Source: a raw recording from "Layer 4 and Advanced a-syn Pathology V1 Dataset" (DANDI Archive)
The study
Alpha-synuclein preformed fibrils, which seed Lewy-like aggregates, were injected into mouse primary visual cortex (V1). Neuronal calcium was then imaged in vivo, in layer 4 at 3-6 months after injection and, in another mouse line, at an advanced stage of pathology.

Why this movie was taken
It is one of many recordings collected to follow V1 activity, here a spontaneous activity run in live Scnn1a-Cre:GCaMP8s mouse 1157, 3 months after injection. The file does not say whether this mouse got fibrils or was a control. Two-photon imaging shows GCaMP8s, a calcium indicator mainly in layer 4 excitatory neurons, brighter when they fire; aggregates are not labelled. Left: fluorescence, fixed contrast. Right: rise above each pixel's 30th percentile in this clip (dF/F), black 0% to white +90%; fine speckle is noise, embossed edges are tissue motion. The clip is a 59.6 s excerpt (raw frames 1667-2266 of 3000, 10 Hz); four raw frames are averaged per movie frame, about 0.4 s apart, so fast events are blurred. Frames were rigidly aligned and smoothed. Scale not recorded; the picture may be rotated or mirrored. The clip was not chosen for its content and may be uneventful.

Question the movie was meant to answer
Which cells, if any, change in calcium signal during the spontaneous run, when, and how are any changes distributed across the field and in time?

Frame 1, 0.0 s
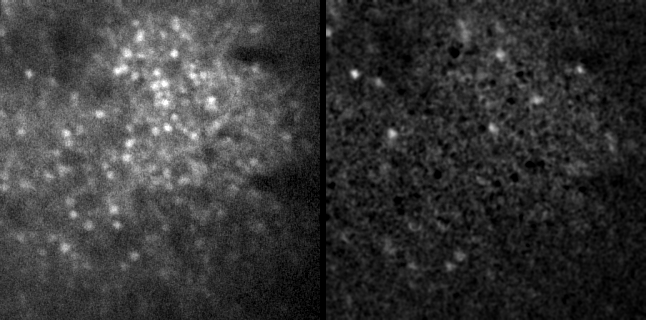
Layer 4 excitatory neurons of mouse V1 are the actors here. In V1 generally, these cells receive thalamic input, excite one another and pass activity mainly to layer 2/3, while inhibitory interneurons keep their firing sparse. When a neuron spikes, voltage-gated channels admit calcium, which GCaMP8s binds and reports as brighter fluorescence; the signal then falls as calcium is pumped out and buffered. With no stimulus-driven programme in this run, activity should reflect ongoing thalamic and recurrent drive and the animal's behavioural state. The wider study asks whether seeded alpha-synuclein disturbs this activity, but this mouse's treatment is unknown and aggregates are unlabelled.

At this moment the network is in a sparse state. Many somata are visible, densest in one patch, but raw brightness also depends on expression and focus, and the dark gaps are probably vessel shadows. Only about ten cells, scattered rather than clustered, stand clearly above their own baseline in dF/F, so most of the bright patch is not in a large transient. Several soma-sized dark spots mark neurons below their 30th percentile, suggesting these cells are quieter now than during most of the clip. Whether the active cells have just fired or are already decaying cannot be told from one frame.

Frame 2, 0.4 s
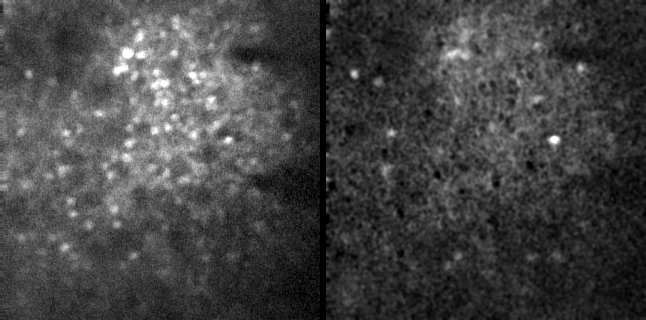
One layer 4 neuron beside the lower edge of a vessel shadow has fired strongly. It was inconspicuous 0.4 s ago and now reaches the top of the dF/F scale, probably from a short burst whose spikes this averaging cannot separate. At the upper edge of the dense patch, a soma that was below its baseline also brightens, with signal beside it.

Several earlier active cells fade, including two inside the patch, which suggests their transients were already decaying; a few others persist. Active membership is therefore turning over rather than one fixed group staying on.

Around these somata, a weak, diffuse rise spreads through the patch and is less evident in the vessel shadows. This probably reflects shared input or low-level activity in labelled dendrites and axons, with some out-of-focus cells. However, the tissue shifted in this frame, so focus change could contribute; the isolated, very bright soma is harder to explain that way.

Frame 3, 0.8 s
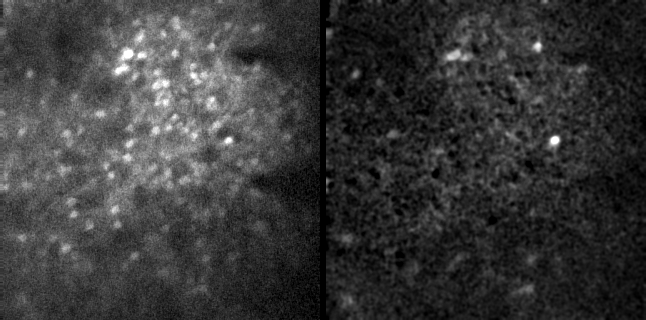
Activity is now concentrated in a few layer 4 neurons while the shared background subsides. The diffuse rise through the dense patch has largely faded within about 0.4 s, so it was either a brief wave of common input and neurite activity or partly a focus shift; its short life fits both.

A neuron at the patch's upper border, near the other vessel shadow, climbs from a faint signal to a strong one, probably because it has just spiked. Two adjacent somata at the patch's upper edge also stand out more sharply, especially one, which makes somatic firing there more likely, although residual motion could exaggerate signal around such bright cells.

The strongly active neuron stays at the top of the dF/F scale, where clipping hides whether it is still firing or starting to clear calcium. Several cells outside the patch dim, consistent with decay after earlier spikes. Recruitment remains sparse and staggered, with no sign of a population-wide burst.

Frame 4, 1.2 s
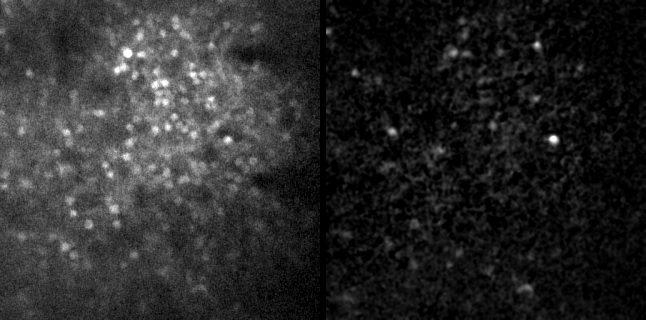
Layer 4 firing remains confined to a few neurons. The strongly active cell beside the vessel shadow still reaches the top of the dF/F scale 0.8 s after it appeared. GCaMP8s usually decays substantially within that time after a brief event, so either the cell kept spiking or its peak was far above the clipped range.

The neuron at the patch's upper border and the adjacent upper-edge somata look dimmer, but the tissue around each falls too. Measured against that surround, the upper-border neuron loses only a little and the adjacent pair hardly changes, so their calcium has barely begun to clear. Meanwhile a soma outside the patch becomes distinct, and two inside it rise weakly. The outside cell probably fired, but refocusing could have helped reveal all three.

The tissue between cells darkens across the whole field, vessel shadows included, as somata sharpen slightly in the fluorescence view. This makes a focus shift a likelier cause of much of the earlier diffuse rise. It also means that dark soma-sized spots need not be unusually quiet neurons, as I first suggested.

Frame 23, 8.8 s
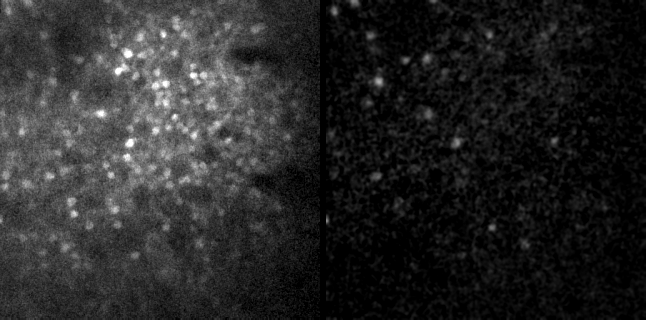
Layer 4 activity stays sparse over these 7.6 s while its members change one by one. The strongly active cell beside the vessel shadow loses more than half its displayed signal by 3.2 s, then keeps a weak tail to 8.8 s. So long a tail is slow for GCaMP8s after a single burst, so the cell probably kept spiking at a low rate, though slow calcium clearance or focus drift could contribute.

The upper-edge pair brightened again at about 2.4 s and then faded, so their activity had not ended. A soma well below the patch brightened from near baseline at about 4.4 s and decayed by 5.6 s, the course of a brief burst. A soma at the side border of the patch rises by 7.6 s, peaks near 8.4 s and stays raised at 8.8 s, when a neighbour outside the patch is also bright; these are probably newly firing neurons.

Elsewhere outside the patch, a dim soma stays elevated from about 3.6 s onward, as does one at the field corner. Tonic firing could do this, but so could slow refocusing. No synchronous burst appears.

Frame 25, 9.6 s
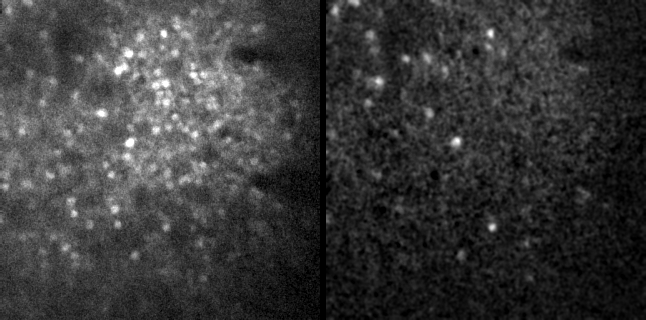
Several layer 4 neurons probably kept or increased their firing over this 0.8 s, but not as a tight group. The soma at the patch's side border strengthens at each step to near the top of the dF/F scale. This stepwise climb suggests that new spikes add calcium faster than it is cleared. A soma at the patch's upper edge and a dim one well below the patch, which also fired briefly near 4.8 s, follow similar rising courses. The cell beside the vessel shadow, still weakly active at 8.8 s, falls to background, as expected once its spiking stops.

A weak rise also builds through the tissue between somata, reaching well beyond the patch. Raw fluorescence climbs by about 11–13% both in the patch and inside the vessel shadows, where little labelled tissue is in focus. Shared drive to labelled neurites, perhaps with increased arousal, could still contribute through out-of-focus light, but so even a rise points at least as much to movement or refocusing, as do two soma-sized dark spots. This diffuse rise therefore cannot be counted as a population burst.

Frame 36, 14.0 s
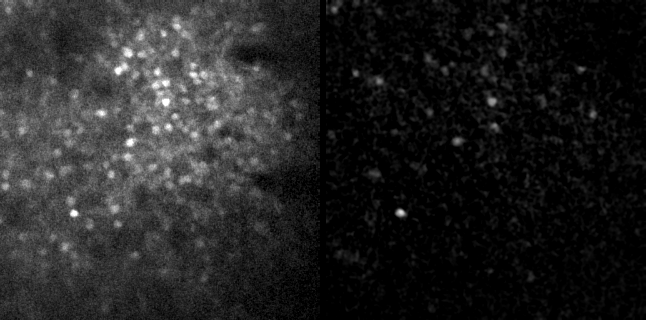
Layer 4 activity passes to new neurons while earlier ones fall quiet. The upper-edge soma and the one well below the patch fade from about 11.2 s, consistent with calcium clearance after their spiking slowed. Within the patch, one soma already raised at 11.2 s and a nearby one that was faint then both peak near 12.8 s, reaching the top of the dF/F scale together, and fade over the next second. Outside the patch, one member of a close pair is near background at 12.4 s, clearly raised at 12.8 s, peaks at 13.6 s and still holds a strong signal at 14.0 s. Its partner stays dim, so it probably fired bursts of its own.

Around 12.4 s the brain moves, smearing somata into streaks, probably because the animal moved; the side-border soma's dip and recovery there may not reflect firing. The two patch somata and the close-pair cell rise in the very next step. Their rise exceeds mere recovery from blur, so arousal or movement-related drive could have recruited them, but a changed focus could have helped. By 14.0 s the diffuse signal collapses field-wide and many persistent somata weaken with it, which suggests refocusing also inflated their earlier, apparently tonic signals.

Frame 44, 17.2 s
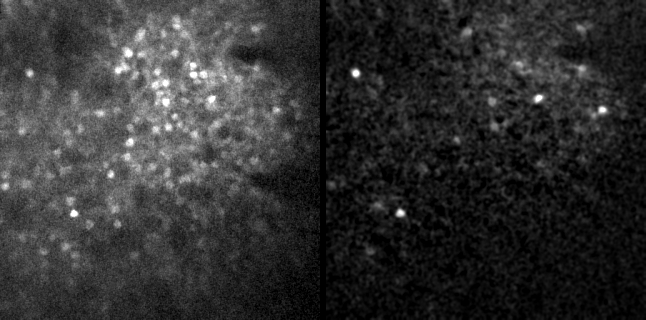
Layer 4 first quiets, then a few separated neurons fire more strongly together, the nearest approach to coordinated activity so far. From 14.4 to 15.6 s the side-border soma and the two patch somata fade, consistent with calcium clearance as spiking slows. A distant soma outside the patch then strengthens from about 15.6 s, another inside it emerges by 16.0 s, and a third at the patch's far edge by 16.4–16.8 s. Within the single 0.4 s step to 17.2 s all three jump to the top of the dF/F scale, a cell just below the upper vessel shadow rises from faint to about 60%, and an upper-border soma rises weakly. The active member of the close pair only dims before recovering, so it probably fired again.

The gradual starts were staggered, but the final step is shared by cells spread across the field. A common input, thalamic, recurrent or arousal-related, could push an already loosely active group together. The diffuse signal rises in the same step, by about 10–14% in the patch and in the vessel shadows alike, and dark spots appear beside somata, so movement or refocusing contributes. The somatic jumps are far larger than that, and most somata show no large transient, so only a small subset is recruited.

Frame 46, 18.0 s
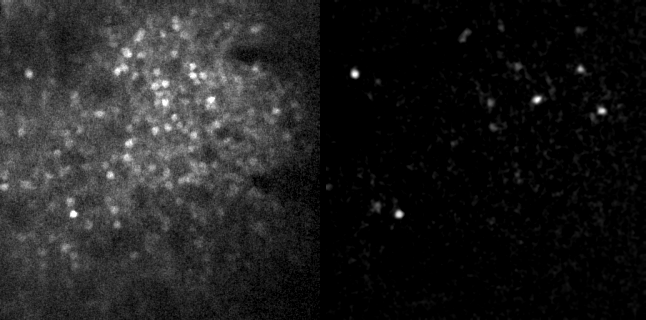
A few layer 4 neurons sustain strong calcium signals while the diffuse signal around them disappears. The three cells that brightened together, and the active member of the close pair, stay prominent at 18.0 s. Their persistence supports real somatic spiking at 17.2 s, rather than a focus change lifting everything. The slight dimming in several of them could be early calcium clearance, but the shared background drop prevents a firm reading.

The neuron just below the upper vessel shadow, which rose with them at 17.2 s, becomes more compact and brighter by 17.6 s and keeps more than half the scale at 18.0 s although its surroundings have gone dark. It therefore behaves as a fifth, weaker member of the active set rather than a cell that fired one brief burst.

The background eases and then collapses across the whole field within 0.4 s, dimming the vessel shadows almost as much as the patch. Fading shared neurite activity is possible, but so broad and even a drop probably also involves axial movement. No new cells join strongly during it, so firing remains sparse.

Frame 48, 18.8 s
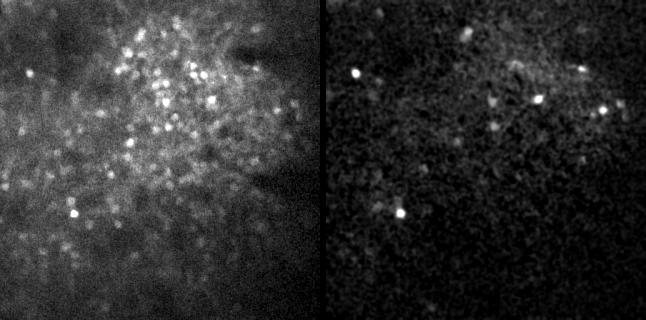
The same four layer 4 neurons probably keep spiking. The distant soma outside the patch, the one inside it, the far-edge one and the active member of the close pair are all at or near the top of the dF/F scale at 18.8 s, 1.6 s after they were first prominent together. Their slight dimming at 18.0 s reversed along with the background, so it was probably not the calcium clearance I suggested. The neuron below the upper vessel shadow also brightens again, perhaps from renewed firing, though its signal becomes stretched.

The diffuse signal returns in two steps, strongest in the patch's upper part. Several weak somata strengthen with it, including one at the upper border, and a faint one appears beyond the far-edge cell. Renewed arousal-linked or thalamic drive could recruit them and their neurites, but dark spots and crescents beside somata show that displacement contributes. The weak risers are therefore uncertain, and strong firing remains sparse.

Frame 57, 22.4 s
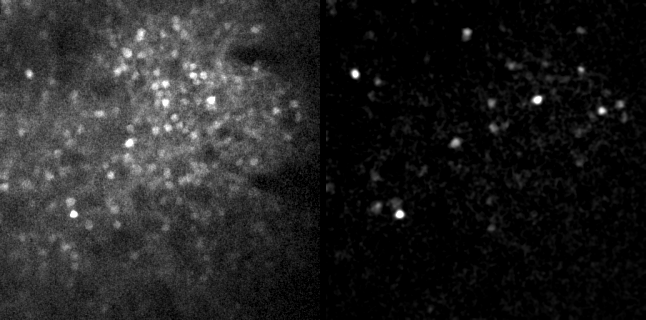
The same four layer 4 neurons probably keep firing for more than 5 s, while two further cells are recruited beside them. The distant soma, the one inside the patch and the close-pair member stay at the top of the dF/F scale through 22.4 s, and the far-edge cell dims only slightly. GCaMP8s would normally fall well within this time after a single burst, so repeated spiking is likeliest. A slow focus drift could contribute, but very few other somata dim over the same period, as refocusing should make many do.

The cell beyond the far-edge one climbs to more than three-quarters of the scale by 20.4 s, and the side-border soma fires again, climbing from moderate at 18.8 s to strong at 20.0–20.4 s while the background changes little. Both then partly decay and linger, suggesting a burst followed by weaker firing. The neuron below the upper vessel shadow gradually dims as its firing probably slows.

The diffuse signal drops sharply between 20.0 and 20.8 s and is nearly gone by 22.4 s. The upper-border soma and the cell beyond the far-edge one outlast it, so the rise in these two, which I called uncertain, was probably real firing.

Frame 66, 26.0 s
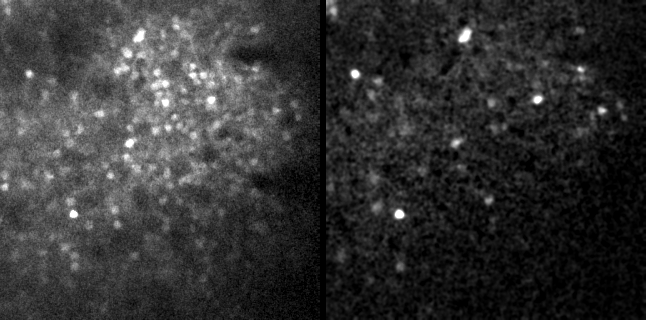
The persistent layer 4 group starts to diverge, while two partly active neurons probably fire again at different times. The distant soma, the one inside the patch and the close-pair member stay near the top of the dF/F scale, so their spiking probably continues. The far-edge cell dims over the interval, consistent with a slowing rate as calcium is cleared.

The side-border soma, moderately active at 23.2 s, strengthens by 24.0 s, stays bright through 25.6 s and then drops, as renewed spiking followed by a pause would produce. The upper-border soma holds a moderate signal until 25.6 s, then jumps to the top of the scale by 26.0 s, in fluorescence too. A burst is likeliest, although a dark streak beside it shows that movement contributes.

The diffuse signal flickers, then rises at 26.0 s, mainly on the side away from the vessel shadows. Shared drive or tilt in the focal plane could cause this; most somata still show no strong transient.

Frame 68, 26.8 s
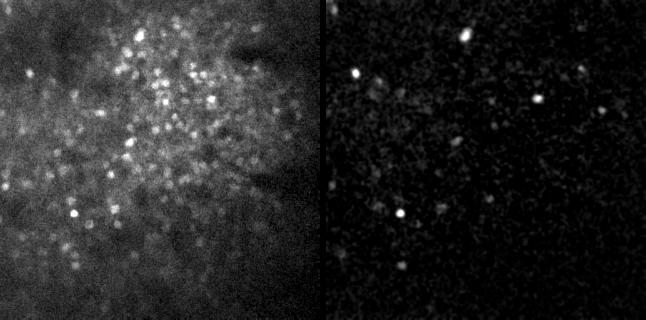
The upper-border neuron's jump now looks like real firing: it stays at the top of the dF/F scale for 0.8 s, even as the diffuse signal collapses and the dark streak beside it disappears. Clipping hides whether it is still spiking or clearing calcium from a large burst. The distant soma, the one inside the patch and the close-pair member also stay bright, so their firing probably continues.

The far-edge cell, the side-border soma and the neuron below the upper vessel shadow dim step by step, consistent with calcium clearance as spiking slows, although the falling background exaggerates this.

That background drops within 0.4 s in most of the patch and lingers longest on the side away from the vessel shadows. Fading shared drive or a focus shift could both cause this. Somata that are not active keep about the same contrast and sharpness throughout, so any focus change is too small to show in them. A soma outside the patch becomes distinct at the same time with only a weak dF/F rise, so its firing is uncertain.

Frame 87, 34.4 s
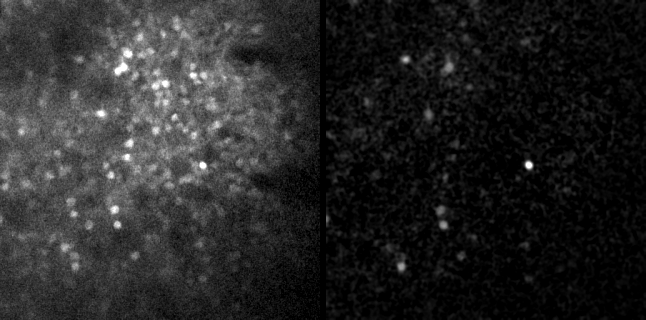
The long-active layer 4 group winds down together, and strong activity passes to other neurons. The soma inside the patch is down to about half the scale by 28.0 s, and the distant soma and the close-pair member fall to weak levels by 30.4 s. The fall takes 2–4 s. In fly visual neurons GCaMP8s halves in about 0.2 s (PMC10060165), so these cells probably tapered their firing rather than stopping at once, unless mouse somata clear calcium much more slowly. The three stay dim when the diffuse signal returns at 32.0 s. The upper-border cell lags, holding about 35–50% of dF/F until roughly 33 s before it fades.

A soma in the lower patch, near the lower vessel shadow, switches on at 28.0 s, dips near 29.6–30.0 s, reaches the top of the dF/F scale by 32.0 s and stays there, probably through continued spiking. Another, well below the patch, peaks around 30.4 s, holds, then dims by 34.4 s. Two neighbouring somata outside the patch and a few near its upper side emerge by 32.0 s with the background. They outlast much of it, which suggests modest firing, though slow refocusing remains possible.

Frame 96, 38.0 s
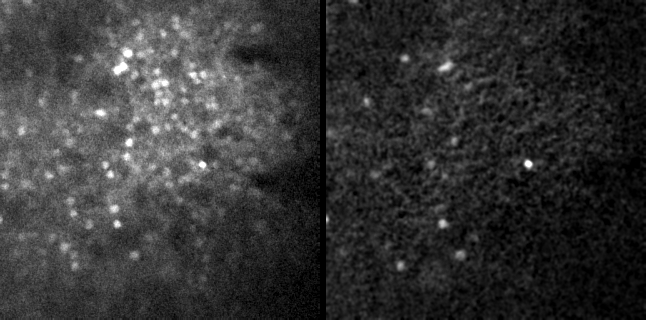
Layer 4 activity first dips, then partly recovers, with a few neurons following their own course. The soma near the lower vessel shadow weakens from 35.2 s to about half the scale at 36.0 s, then climbs back, reaching the top of the dF/F scale by 37.6 s. A pause in spiking followed by renewed firing would do this, but several weaker cells dim over the same period, so a focus shift could contribute to the dip.

The side-border soma fires again, strengthening from 35.2 s, peaking near 36.0 s while the background is absent and lingering to 37.6 s. That independent timing favours a modest burst. The soma well below the patch only fluctuates around half the scale, with a dip at 37.2 s, so it probably keeps firing weakly. One outside the patch's upper side recovers from about 36.4 s. Another soma below the patch emerges by 37.6–38.0 s, and one of the two neighbouring cells outside the patch strengthens from about 37.2 s, probably as they fire.

The diffuse signal flashes up for one step at 36.4 s, then returns by 37.6 s. Shared drive is possible, but the embossed texture and a stretched upper soma at 38.0 s show tissue motion, so the late rises are less certain.

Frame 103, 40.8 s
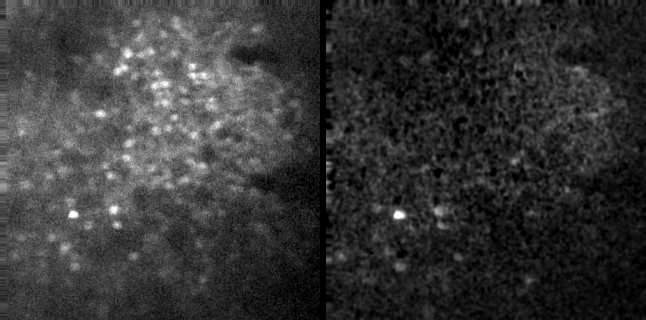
Strong layer 4 activity changes hands again, while the brain probably moves. The soma near the lower vessel shadow dims through 38.8 s, as expected when spiking slows and calcium clears. A close neighbour brightens as it fades, is the stronger of the two by 39.2 s and then also declines. They appear as two separate somata, so the neighbour probably fired independently.

Two lower somata are bright only around 39.6–40.4 s, consistent with brief bursts. The active member of the close pair, silent since about 31 s, jumps from near background at 40.0 s to the top of the dF/F scale by 40.8 s, making renewed firing likely. In the same two frames the far-edge cell, the one beyond it and the one below the upper vessel shadow, its partners in the earlier long episode, also rise weakly. They could be briefly re-recruited with it, but movement could equally bring them into focus.

Larger alignment shifts from 38.8 s and smearing at 39.2 and 40.4 s suggest that the animal moved. The late diffuse rise is strongest on the vessel-shadow side, while dark spots multiply elsewhere in the patch; displacement or focal-plane tilt explains this better than shared drive. Fading of weaker cells is equally uncertain.

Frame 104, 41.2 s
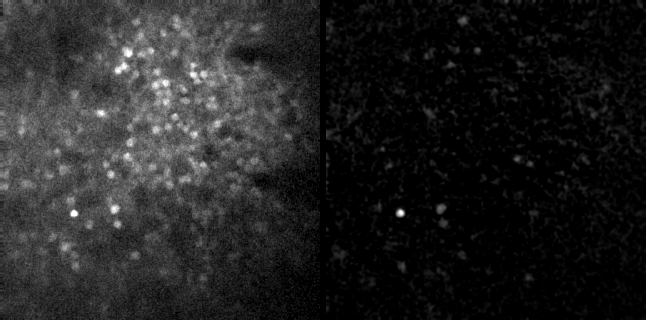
Layer 4 is left with one strongly active neuron as the tissue probably settles after the movement. The active member of the close pair stays near the top of the dF/F scale and becomes rounder and more compact, while the signal around it collapses. This supports real firing, although 0.8 s is too short, and the peak too clipped, to separate continued spiking from slow decay after a large burst. The cells that rose weakly with it at 40.4 s have almost vanished, so focus during the movement probably contributed to theirs. Two nearby somata stay weakly raised but dimmer, consistent with calcium clearance, though the falling background contributes.

The diffuse signal drops across the field within 0.4 s, by much the same fraction in the patch and the vessel shadows, as somata sharpen in fluorescence and the alignment shift shrinks. A return toward the earlier position and focus explains this better than a sudden loss of shared drive. A weak pair in the lower patch becomes distinct: it is the soma near the lower vessel shadow and its close neighbour, both at the end of their decay rather than newly recruited.

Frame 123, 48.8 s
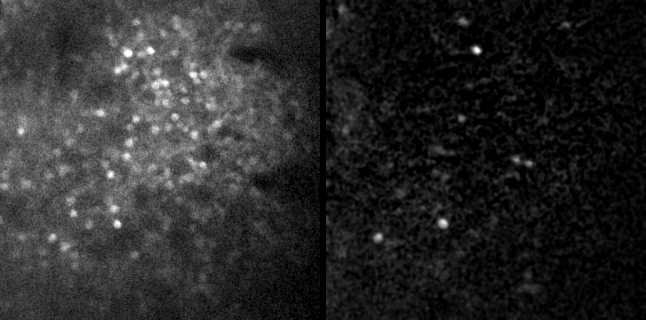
Layer 4 falls almost silent, then a few separated neurons restart one after another. The active member of the close pair is weak by 42.4 s and near background by 43.6 s. Its signal roughly halves each second, which fits calcium clearance after a strong burst better than continued spiking. At 42.4–43.6 s almost no cell shows a clear transient and the diffuse signal is minimal. Reduced shared drive is possible, as is a focus change, though many somata remain distinct in fluorescence.

The diffuse signal is back by 44.8 s, before the strong somatic activity. A soma outside the patch then climbs from faint at 46.4 s to strong at 47.6 s and stays raised. Another, one of the two fading neighbours at 41.2 s, is weak at 47.6 s but near the top of the dF/F scale by 48.8 s, as is a soma at the patch's upper edge, which jumps at 48.0 s. These staggered rises exceed the background change, so local spiking is likely. The soma near the lower vessel shadow fires moderately again around 48.0 s, and its close neighbour strengthens as it fades by 48.8 s. They took turns in this order ten seconds earlier, which could reflect shared local input or chance.

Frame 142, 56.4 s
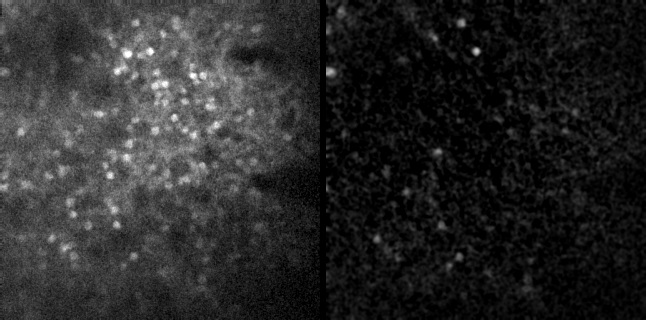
Layer 4 returns to weak, scattered activity, then a small set of separated neurons becomes active. By 50.0 s the strong upper-edge soma and the two strong cells outside the patch have all dimmed, consistent with calcium clearance, though the near-total loss of diffuse signal exaggerates it. One outside cell partly recovers by 51.2 s and then fades, while the other lingers weakly, perhaps with occasional spikes.

At 52.4–52.8 s the close neighbour of the soma near the lower vessel shadow fires again, and a lower-patch soma brightens with it, against a low background. Activity is weak at 53.6 s.

Between 54.0 and 54.8 s several widely spaced neurons then rise: one inside the patch nearly reaches the top of the dF/F scale at 54.8 s, an elongated upper signal that may be two adjoining cells brightens at 54.4 s, and a soma near the side border becomes moderate. The upper-edge soma follows from 54.8 s and is compact and bright at 56.4 s, as is a neighbour toward the field edge; a soma at the side edge of the field joins and persists. Separate peaks favour renewed spiking, perhaps helped by shared drive. The diffuse signal returns at 54.0 s across both halves of the field and the vessel shadows alike, and some signals blur at 55.2 s, so movement contributes.

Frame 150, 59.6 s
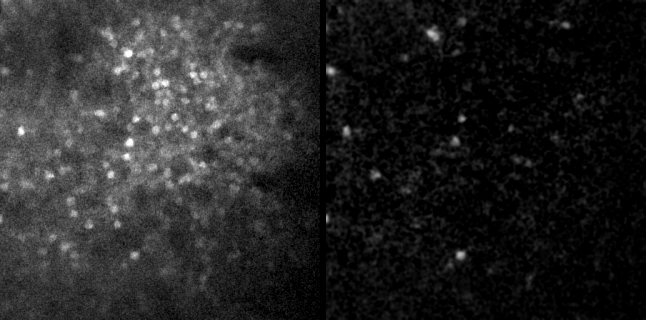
Layer 4 ends the clip as it began, with a few scattered neurons replacing one another. The upper-edge soma stays bright at 56.8 s, then fades to background by 59.2 s, consistent with calcium clearance after its renewed burst. The soma at the side edge of the field stays bright to the end, so it was probably really firing.

The side-border soma, active several times earlier in the clip, switches on again at 58.0 s and persists; one close to it is distinct by 59.2 s. The soma near the lower vessel shadow, another repeat participant, peaks briefly around 58.0 s. Two somata outside the patch strengthen between 59.2 and 59.6 s while the diffuse signal falls, and a soma below the patch that had also brightened near 38.0 s climbs from 56.4 s, all favouring local spiking. The elongated upper signal strengthens too, in the same place as at 54.8 s, which suggests one or two adjoining cells firing again rather than movement alone.

So activity draws repeatedly on some of the same neurons, sparsely and mostly at different times, without a convincing population-wide burst. It cannot reveal any effect of alpha-synuclein.

